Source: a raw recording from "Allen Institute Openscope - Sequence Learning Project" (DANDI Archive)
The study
Head-fixed mice on a running wheel passively watch three 2 s greyscale natural movie clips (A, B, C) while four visual cortical areas are imaged at two depths each. Sessions in random order come before and after training on the fixed sequence A-B-C. The project asks whether cortical neurons come to predict a learned sequence, and whether this is common to several areas.

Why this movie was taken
It is one recording of many, not chosen for its content, from a random-order session with no earlier training on record, 11 min in. Awake female mouse 686385 (157 days; Cux2-CreERT2;Camk2a-tTA;Ai93), GCaMP6f in upper-layer excitatory neurons (brighter when a cell fires). Two-photon, single plane, anteromedial visual cortex (AM), 275 µm deep. Left: fluorescence; right: same field as dF/F against each pixel's clip median, 0 to +30%; flickering speckle is noise. 142 frames, 0 to 59.25 s (about 0.42 s each, 4 raw frames averaged); 1.21 µm pixels. Motion-corrected by the authors; no bleaching correction. Running speed 0 throughout. Onsets (s): A 0.8, 4.8, 16.8, 42.8, 44.9, 46.9, 56.9; B 6.8, 12.8, 18.8, 24.8, 28.8, 32.8, 36.8, 38.8, 40.8; C 10.8, 14.8, 20.8, 22.8, 26.8, 50.9, 52.9, 54.9; grey -1.2, 2.8, 8.8, 30.8, 34.8, 48.9, 58.9.

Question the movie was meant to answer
Which cells or regions change in fluorescence, when, and does this relate to the clips or grey screen?

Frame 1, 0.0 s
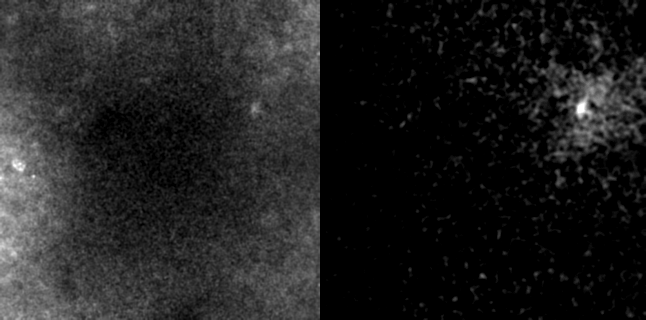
The tissue is layer 2/3 of anteromedial visual cortex, where excitatory pyramidal neurons combine input from other visual areas, the thalamus and their neighbours. Each spike opens voltage-gated calcium channels, and the calcium brightens GCaMP6f in somata and in the surrounding neuropil of dendrites and axons. Single spikes are easily lost: in this mouse line only about 40% were detected even in close-up recordings of single cells (PMC8060029). The experiment asks which cells respond to clips A, B and C; with no training on record, this session gives a baseline for any later sequence prediction.

The screen has been grey for 1.2 s and the mouse is still. Most of the population is near its own baseline, but one compact structure on the right side of the field, probably a soma, is already high in calcium and also visible in raw fluorescence. A weaker rise surrounds it and fades out over roughly 80 µm. That halo could be active neuropil or blurred light from an active cell or dendrite outside the plane. The activity could be spontaneous, or the tail of a response to the preceding stimulus or to its offset. The ring-like cell at the opposite edge is bright without a dF/F rise, so its brightness reflects resting fluorescence, not new firing. The dim centre probably lies beneath a light-absorbing vessel, so activity there may be missed.

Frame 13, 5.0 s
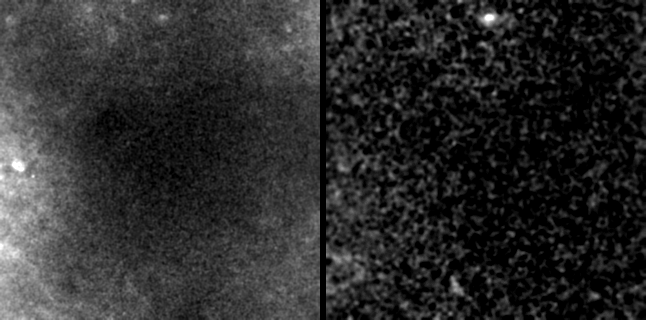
The first active cell falls silent and others take over one or two at a time, as expected from sparse firing in layer 2/3. The cell on the right keeps only a faint residue at 0.8 s and none by 1.7 s, a normal GCaMP6f decay as calcium is pumped out. Its halo fades with it, so the two shared a source or a common drive, but this cannot separate neuropil from out-of-focus light. Because it peaked before clip A began, clip A did not cause it.

Late in clip A and into the grey that followed, a small structure near the top edge rises modestly. At 5.0 s, about 0.2 s after A returns, a different compact structure on that edge, probably a soma, brightens sharply. An onset response is possible, but it is absent 0.9 s into the first A, though a brief response could have ended by then.

The ring-like cell is slightly brighter than at the start, but its outline does not change beyond the noise, so neither a burst nor a focal shift is shown. The weak, broad background rise is present at 5.0 s but not 0.4 s earlier; one frame cannot separate neuropil activity from a change in light or blood.

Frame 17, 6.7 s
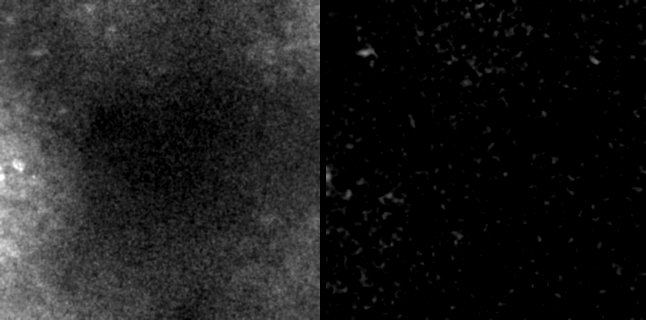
Activity passes from one neuron to another during this second clip A, so layer 2/3 still carries only a few active cells at a time. The top-edge cell stays high until 5.5 s, is almost gone by 5.9 s and then returns to baseline, as expected after a short burst while calcium is cleared. A second compact structure, probably a soma in the upper left, rises at 5.9 s, peaks near 6.3 s and is fading by 6.7 s. Its rise begins about 1.1 s into A and precedes B, so B did not cause it. The two cells may prefer different moments of the movie, but spontaneous firing would look the same until A repeats.

A patch near the left edge brightens only at 5.5 s, and at 6.7 s, 1.9 s into A, a faint spot appears on the edge itself, beside the ring-like cell; neither is strong enough to call firing yet. The broad background rise switches on and off between frames while the tissue shifts by less than 0.3 µm, so sideways movement is not the cause. Light, blood and neuropil remain possible.

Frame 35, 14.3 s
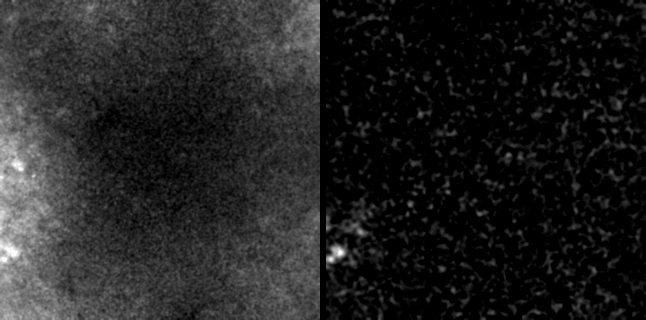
Firing stays sparse and keeps changing hands, but different cells are active in the two B clips. The upper-left cell fires again 0.8 s into the first B, followed by a patch below it that peaks at 8.4 s. Because this cell also rose late in A, it is not selective for one clip. In the second B both are quiet. Instead a spot on the lower-left edge with a thin process is bright at 13.9 s, 1.1 s into B, and a second cell beside it takes over at 14.3 s. The lack of a match argues against strong, reliable B responses in these cells.

A cell near the top is active for about four seconds, the longest episode so far. It begins to rise at 8.4 s, late in the first B, peaks at 9.2 s in grey and again at 12.2 s in C, so it is neither an off response nor a response to C alone. The ring-like cell also shows a modest dF/F rise at 7.6 s and from 9.2 s until C begins, so low-rate firing is plausible.

At 10.9 s a row of fine beads and two isolated dots light up near the left edge and fade within about a second, probably an axon or dendrite with varicosities; C had only just begun. A weak background rise starts on the right in grey, before C, then spreads and persists; neuropil activity is possible, as is slow drift.

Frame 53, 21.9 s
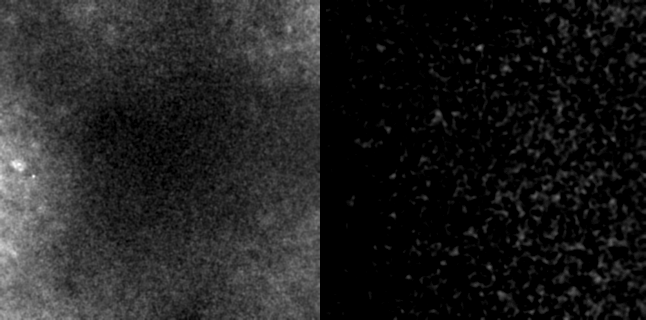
Firing keeps moving between small groups of layer 2/3 cells. The cells that fired in B are nearly quiet by 15.5 s, as calcium is cleared. Late in C a cell inward from the left edge is active at 16.0 s and a pair in the upper right at 16.4 s. The pair is already up before A begins at 16.8 s, so A did not cause it.

At 17.2 s, 0.4 s into A, the inward cell fires again as branching threads light up between it and the edge. They include the edge spot and thin process seen in B at 13.9 s, so these are probably parts of one arbor, active in both clips. Two further cells near the top follow at 18.1 and 18.5 s as the inward cell fades, and all are quiet by 19.3 s. A may recruit this succession, but coincidence is not excluded.

In the third B the left-edge structures do not visibly repeat. The diffuse upper-left patch from the first B does return, peaking at 20.2 s, 1.4 s into the clip, and fading by 20.6 s; it was absent in the second B. At 21.4 s, 0.6 s into C, a compact cell above the ring-like cell rises by over 30% in a single frame and is almost gone in the next, which is abrupt for a burst.

By 21.9 s the left side of the tissue has fallen below baseline together, graded across the field. A light or blood change is likelier than simultaneous neuronal silence.

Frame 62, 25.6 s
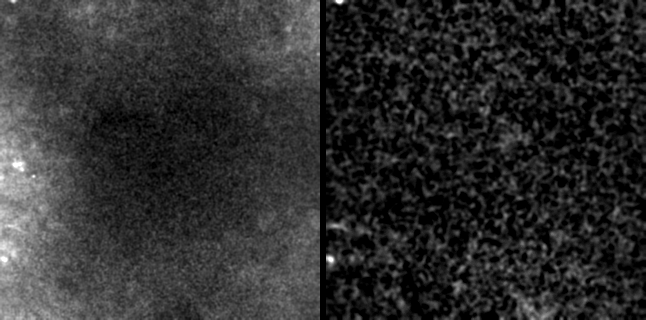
Layer 2/3 firing passes through several small groups as C ends, repeats and gives way to B. By 22.7 s, late in the first C, the ring-like cell brightens with a clear dF/F rise, consistent with a brief burst, and is back near baseline by 23.1 s.

A structure at the upper-left edge is already rising at 22.7 s, so the repeat of C did not trigger it. It stays high through the repeat and into B, about three seconds in all, suggesting continued firing. Two probable somata near the top appear together at 23.1 s, 0.3 s into the repeat, and fade by 24.4 s. This fits a shared onset response, but one of them is the cell with the long episode through B, grey and C, so it is not selective for C, and firing late in the first C is possible.

At 25.6 s, 0.8 s into B, the lower-left edge spot lights up together with a thin process. They occupy the same places as the pair seen at 13.9 s in B and 17.2 s in A, so this arbor has now been active in two B clips at a similar phase, but also in A.

The background recovers by 22.7 s, dips again at 23.5 s and is back by 25.6 s while the cells follow their own time courses. These swings match neither the clips nor the cells.

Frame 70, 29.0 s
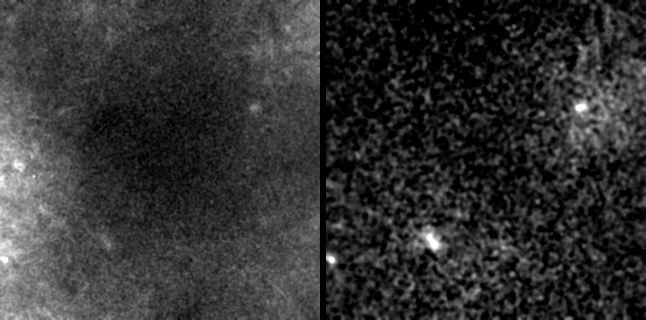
Three compact structures become bright together just after C gives way to B, after nearly quiet tissue at 28.6 s. By 29.0 s, 0.2 s into B, the lower-left edge spot and a lower-left cell are high, and a cell on the right brightens within a broad halo. A shared response to the transition is possible, though the rise must be fast.

The edge spot and its thin process stay high at 26.1 s, supporting a dendrite or axon, and are quiet by 26.9 s. The spot's return in this B makes three B clips out of five, which hints at a B response, but the phase differs and it was also active in A at 17.2 s. The lower-left cell also appears at 27.3 s, 0.5 s into C, so it is not B-selective; it vanishes by 27.7 s, so that event was brief.

The right-hand cell lies where the cell active in grey at 0 s was; its recurring halo again suggests a shared source. The tissue does not shift sideways at 29.0 s and its fine texture stays within its usual range, so a focal shift is a poor explanation for this synchrony. Chance overlap of independent bursts is the main alternative.

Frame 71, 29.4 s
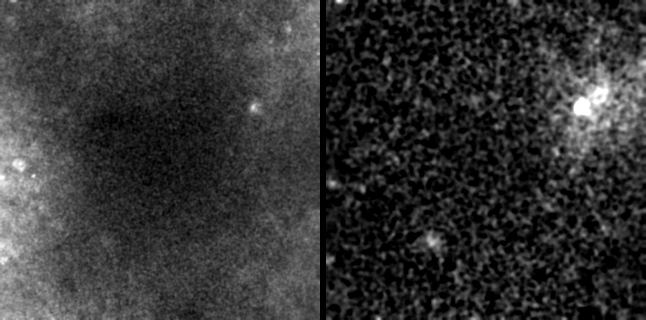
The right-hand neuron keeps firing, probably in a burst, while its two apparent partners fall back, so the three-cell event at the start of B is splitting into separate time courses. By 29.4 s, 0.6 s into B, its soma is larger and brighter in dF/F and clearly brighter in raw fluorescence, as calcium builds up faster than it is cleared. The left-edge cell is nearly quiet and the lower-left cell is fading.

A ring with a dimmer centre has appeared beside the active soma, probably a second pyramidal cell with GCaMP6f excluded from its nucleus. The pair could share input or be connected, but one coincidence cannot show either.

The halo strengthens with the pair and is brightest around it, while the rest of the tissue barely changes. This favours local neuropil or blurred cell light over a global light change, and makes focal shift less likely for this cell. The timing fits a B response, but earlier sampled B clips showed no comparable one and this cell was also active in grey, so spontaneous firing remains plausible.

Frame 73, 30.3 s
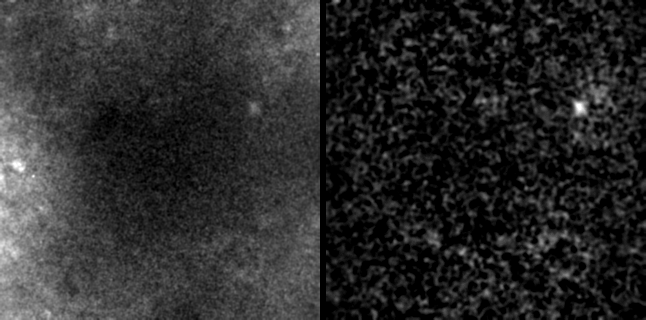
The right-hand neuron has probably ended or slowed its burst, and its calcium is being cleared during the second half of clip B. Its soma falls by about half in dF/F by 29.8 s, then more slowly, but is still active at 30.3 s, 1.5 s into B. Its neighbour loses its clear ring and leaves only a faint patch, so the pair declined together but to different levels.

The halo collapses by about two thirds within one frame, faster than the soma. Blurred light from that soma should fall in step with it, so the halo must come at least partly from neuropil, the neighbour or a cell outside the plane. Tissue position and fine texture are steady, so a focal shift is unlikely to have made the fall.

A probable soma nearer the centre appears only at 29.8 s, also faintly in raw fluorescence, and is almost gone by 30.3 s. This fits a brief late-B response or spontaneous firing. The lower-left cell has returned nearly to baseline.

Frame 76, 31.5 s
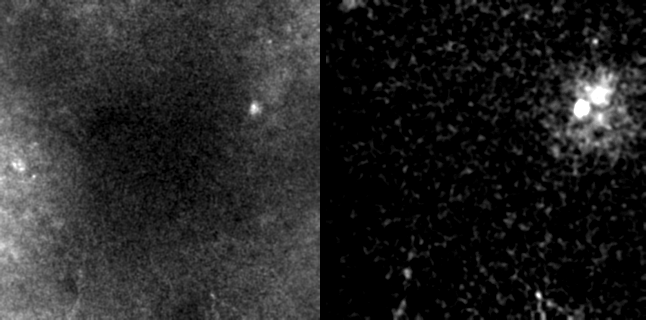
The right-hand neuron has resumed firing, so the fall at 30.3 s was a pause in its activity, not the end of it. Its soma and the neighbouring cell brighten together at 30.7 s, just before grey, so the change to grey probably did not start this. Both dim by 31.1 s, then surge at 31.5 s, 0.7 s into grey, when the soma reaches its highest calcium so far, about 70% above baseline. An off response may add to the second rise, but repeated spontaneous bursts fit as well; the earlier changes to grey at 2.8 and 8.8 s showed no such event. The repeated pairing strengthens the case for shared input or coupling.

The halo regrows around the pair, with a small spot below, while the surrounding tissue darkens. This favours a local source, either neuropil or blurred cell light, over a global light change.

A probable soma at the lower right flashes only at 30.7 s. Fine threads appear at the bottom edge at 31.5 s, probably dendrites or axons filling with calcium. The tissue has not shifted and its texture is within its usual range, so they are better read as a brief event of their own than as a focal shift.

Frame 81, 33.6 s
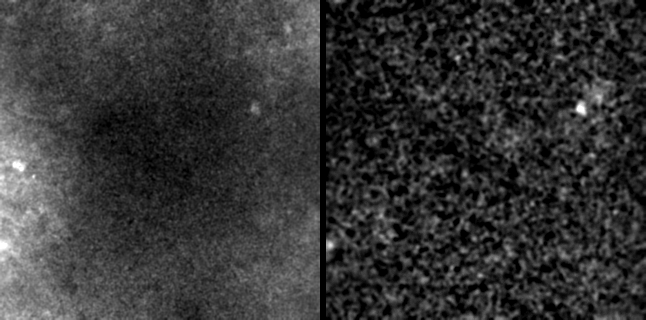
The right-hand neuron winds down through the rest of the grey period, and the next B does not restart it. Its soma falls by half between 31.5 and 32.4 s and then declines slowly, still about 20% above baseline at 33.6 s. GCaMP6f usually decays faster after a short burst, so this slow tail suggests either continued sparse firing or a large calcium load. The neighbour fades over about 1.5 s and leaves a weak patch, while the halo halves within one frame and is lost in noise by 33.6 s. The bottom threads fall by more than half by 31.9 s, a rate that ordinary calcium clearance can explain.

At 33.6 s, 0.8 s into B, the pair is still declining, although it was strongly active at 0.6 s in the previous B. This weakens the B-response reading and favours spontaneous bursting.

A left-edge cell brightens weakly at 33.6 s, also in raw fluorescence. It lies about 18 µm from the edge spot that was active at 25.6 s, so it is probably a different structure and not a repeated B response. A weak rise of about 4% spreads across the tissue from 33.2 s: B-driven neuropil is possible, but its breadth also fits a light or blood change.

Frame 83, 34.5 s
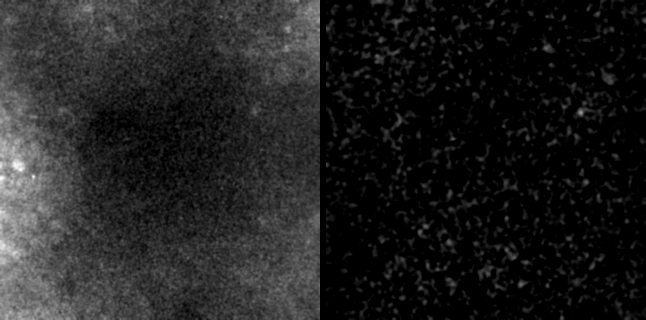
The right-hand neuron's long active episode is nearly over while clip B is still playing. Its soma holds near 18% at 34.0 s and is barely above baseline at 34.5 s, 1.7 s into B, as the calcium left from its bursts is cleared. The neighbour's patch fades too, so this B revived neither cell.

The left-edge cell is already quiet at 34.0 s, so its event was brief. The separate edge spot that was active in three earlier B clips stays silent in this one, which weakens the case for a regular B response there. A patch low in the tissue, perhaps neuropil or an out-of-focus cell, brightens only at 34.0 s and is nearly gone by 34.5 s.

At 34.5 s most of the tissue falls slightly below baseline at once, without any sideways shift or change in fine texture. A light or blood change is likelier than simultaneous silencing, and may exaggerate the soma's final drop a little. The weak rise noted from 33.2 s therefore reverses while B continues, making sustained B-driven neuropil less likely.

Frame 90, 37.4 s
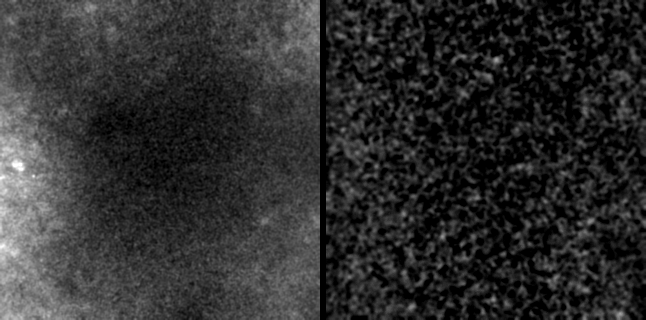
Layer 2/3 is in a quiet spell: no neuron here fires strongly through the 2 s of grey or the first 0.6 s of the next B, so neither transition recruits a visible group. The right-hand neuron is still losing its calcium. Its small dF/F spot persists at 35.3 s and faintly until about 36.6 s, then is lost by 37.0 s. Slow clearance or a few late spikes could explain this tail. B has again failed to restart it, which further favours spontaneous bursting.

A compact structure near the upper-right edge brightens only at 35.3 s, 0.5 s into grey. A brief off response is possible, but one short, weak event cannot establish it. Neither left-edge structure is active at 37.4 s.

The tissue-wide signal dips at 35.3 s, rises by 36.6 s while the screen is still grey, then sags and rises again. B therefore did not start the rise. These swings scale with how bright each part of the tissue is at rest, as a change in laser power, blood absorption or widespread neuropil activity would, and unlike stray light from the screen.

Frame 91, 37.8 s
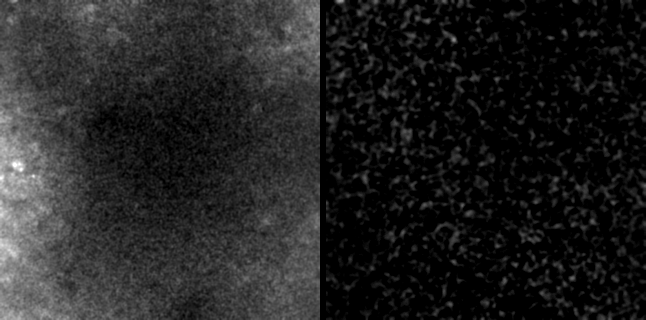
Layer 2/3 stays quiet 1.0 s into clip B, and no neuron shows a convincing calcium rise. The lower-left edge spot, which was active about 0.8 to 1.3 s into two earlier B clips, is silent. Calcium from a similar burst should be visible now, so this miss further weakens the case for a reliable B response.

The tissue-wide signal falls by about 3% within one frame and returns to baseline, a reversal like the one at 34.5 s. The tissue does not shift sideways and its fine texture stays within its usual range, so movement is a poor explanation. A change in light or blood would fit. A fall in neuropil firing cannot be ruled out on speed alone, because single cells here have lost more than half of their signal in one frame. A faint ring low in the tissue could be a soma outline, but it is no stronger than the noise. A small spot at the upper-left edge needs another frame before it can be called firing.

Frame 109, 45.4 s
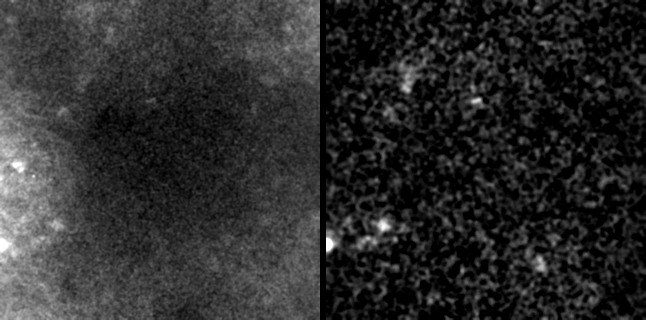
The quiet spell ends as left-edge neurons take turns firing, and one shows its dendritic tree. The bright-resting, ring-like cell is active at 39.1 s, 0.3 s into B, but not at 40.3 or 41.6 s, despite another B onset at 40.8 s. A structure at the upper-left edge, active earlier in C and B, is raised again from 41.2 to 42.4 s.

A second neuron, cut by the field's left edge, is active at 40.3 s, late in B, with weak signal around it, and is nearly quiet as A begins. It lies where the brief 33.6 s event was. By 44.1 s, 1.3 s into A, its probable soma is bright again and branching processes radiate from it. These are probably dendrites, their calcium channels opened by back-propagating spikes. Firing in both clips argues against clip selectivity; A may drive the stronger event, but spontaneous bursting fits too.

The branches lose about three quarters of their signal by 44.5 s, while the soma stays bright through 45.4 s, 0.5 s into the next A. Tissue position and texture do not change, so fast clearance from thin dendrites is likelier than a focus shift, and continued firing at a lower rate could hold the soma up. At 45.4 s the inward cell that fired in A at 17.2 s is active once more, at a similar phase of the clip. A small structure nearer the centre stays active, and a diffuse upper-left patch joins it. On the left edge beside the ring-like cell, a weak rise appears at 45.0 s, just as one A ends and the next begins.

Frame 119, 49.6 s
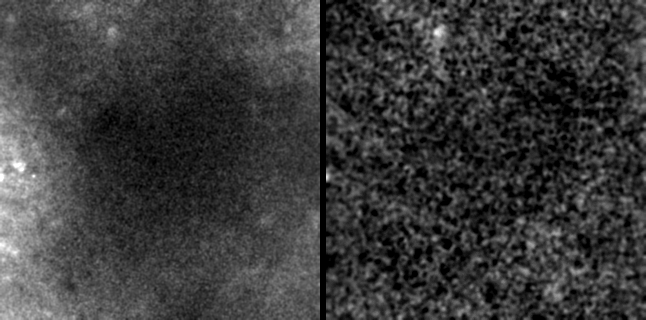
Two successive A clips draw out several left-side neurons, and some fire at repeatable phases of the clip. The clearest is a cell on the left edge beside the ring-like cell. It rose weakly as the previous A ended at 45.0 s, more strongly at 47.1 s as the next A ended, and is bright at 48.7 s, 1.8 s into this A, fading in grey by 49.6 s. A faint spot there at 6.7 s had the same phase of A. Late A may therefore drive it, although the A clips at 0.8 and 16.8 s had no such event.

An upper-left cell is strongly active at 46.2 s, 1.3 s into A, falls by 46.6 s and returns weakly at 48.7 s, late in the next A. It lies about 80 µm from the cell active at 6.3 s, so it is a different neuron. The inward cell peaks at 45.8 and again, most strongly, at 47.5 s, 0.6 to 0.9 s into A. With 17.2 to 17.6 s that makes three A clips at a similar phase, but it also fired in C at 16.0 s and missed other A clips.

The branching soma fades through the first A. At 48.3 s its neighbour, about 17 µm away and last bright in B at 14.3 s, fires briefly. At 49.6 s, 0.7 s into grey, a cell near the top is weakly active, perhaps an off response, though it also fired in A at 18.1 s. A broad background rise of nearly 6% covers the tissue in that frame alone; light or blood is likelier than neuropil firing.

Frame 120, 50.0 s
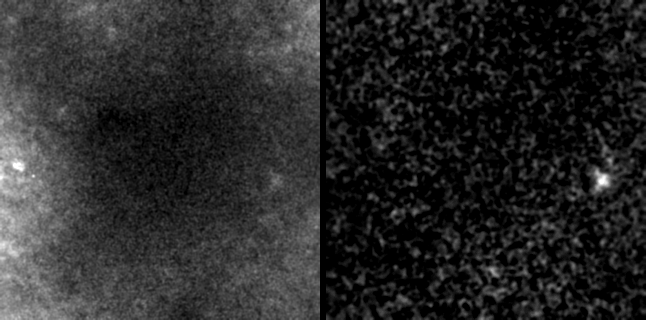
Firing in AM passes during grey from the cell near the top to a neuron on the right. By 50.0 s, 1.1 s into grey, the right-side soma is raised by about 24% in dF/F and newly distinct in raw fluorescence, so it probably fired a short burst since 49.6 s. A short streak just above it may be a dendrite filling with calcium, though it barely exceeds the noise. The top cell is back at baseline, so any off response there was brief.

This soma lies about 90 µm from the right-hand neuron that burst at 29 to 32 s, so it is a different cell and does not extend that neuron's record in grey. It was silent in the earlier grey periods, apart from a weak rise at 36.1 s, which makes a regular grey response unlikely; spontaneous firing fits. It has no halo like that of the earlier neuron.

The rest of the tissue falls from its one-frame rise most of the way back to baseline, again favouring a light or blood change over collective silencing. Since the soma brightens against that fall, a general brightness change cannot explain it.

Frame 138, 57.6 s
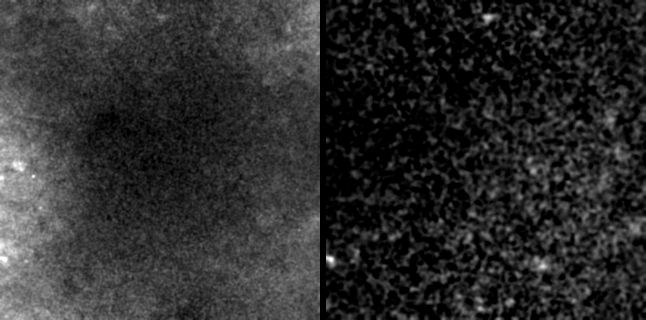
Layer 2/3 is mostly quiet through three consecutive C clips, apart from a second right-side neuron. The soma active at 50.0 s has halved by 50.4 s and is gone by 50.8 s, consistent with calcium clearance after a short burst. A different soma, about 50 µm below it, fires at 53.4 s, 0.5 s into the second C, and decays by 54.2 s. It fires again at 55.0 s, too soon after the third C began to be driven by it, and is gone by 56.3 s. Two events in C at different phases, and none in the first C, make a reliable C response unlikely. A diffuse upper-left patch rises only around 55.5 s. The left-edge cell that fires late in A also rises weakly at 56.3 s, 1.4 s into C, so it is not silent outside A.

By 57.6 s, 0.7 s into A, small structures are active at the top, lower right and lower-left edge. The top one is the cell that fired at 5.0 to 5.5 s, also in A, but the five A clips since the second start or pass without it or with only noise. The edge spot is the one seen in B at 25.6 s and in A at 17.2 s, about 20 µm from the branching soma, so it follows no single clip.

The right side dims slowly from 50.4 s and rises again by 57.6 s while the left changes less. A blood or light change fits, although neuropil may contribute.

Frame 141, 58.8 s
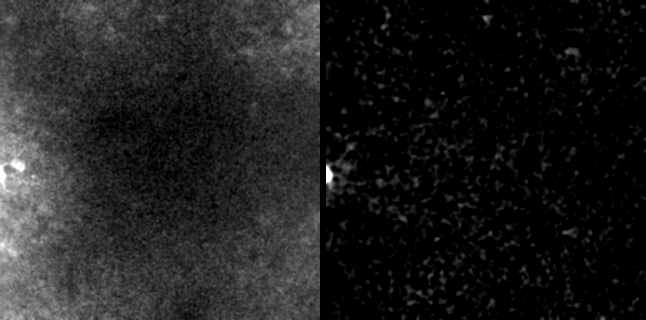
The pyramidal neuron at the left edge, beside the bright-resting ring-like cell, probably fires a burst at the very end of clip A. It is quiet at 58.4 s but saturates dF/F and stands out in raw fluorescence at 58.8 s, 1.9 s into A. Faint processes fan out from it, probably dendrites filling with calcium as spikes spread back into them. The rise precedes grey, so this is no off response. This cell also rose as A ended at 45.0, 47.1 and 48.7 s, so it has now done so in the last four A clips, all within 1.8 to 2.2 s of clip onset, whatever came next. A late-A response is now the better reading, though the first and third A clips lacked it and one weaker rise fell in C. The field edge cuts the cell, but the tissue does not shift, so movement cannot explain the rise.

The lower-left edge and lower-right structures are gone by 58.0 s, so their events were small and brief. The top cell peaks at 58.0 s and is nearly quiet by 58.4 s, while weak spots on the left last one frame each.

The right-side signal falls progressively while A continues, which argues against sustained A-driven neuropil; light or blood changes remain likelier.

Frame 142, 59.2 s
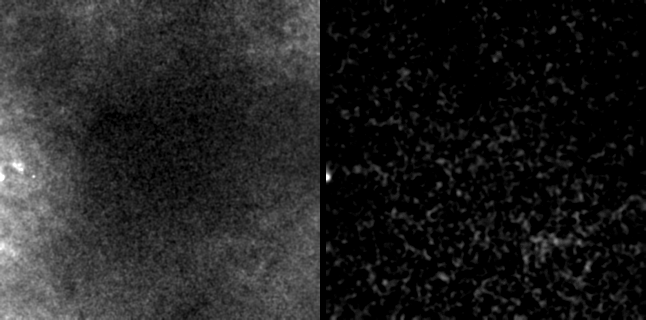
The left-edge neuron has probably stopped or slowed firing, and its calcium is falling 0.3 s into grey. Its soma still saturates dF/F, but over a much smaller area, and it is smaller and dimmer in raw fluorescence. The faint processes have vanished. Thin dendrites have more membrane for their volume and can clear calcium faster than a soma, and the unchanged tissue around it gives no sign of a focus shift.

A weak, diffuse patch rises at the lower right, with a faint thread toward the right edge. This could be neuropil or a dendrite, perhaps an early off response, but one frame cannot settle it.

The movie ends with sparse, shifting activity. Most active cells followed neither one clip nor grey reliably. This edge neuron is the exception worth testing: it was active as A ended in each of the last four A clips, and faintly in the second, but not in the first or third.

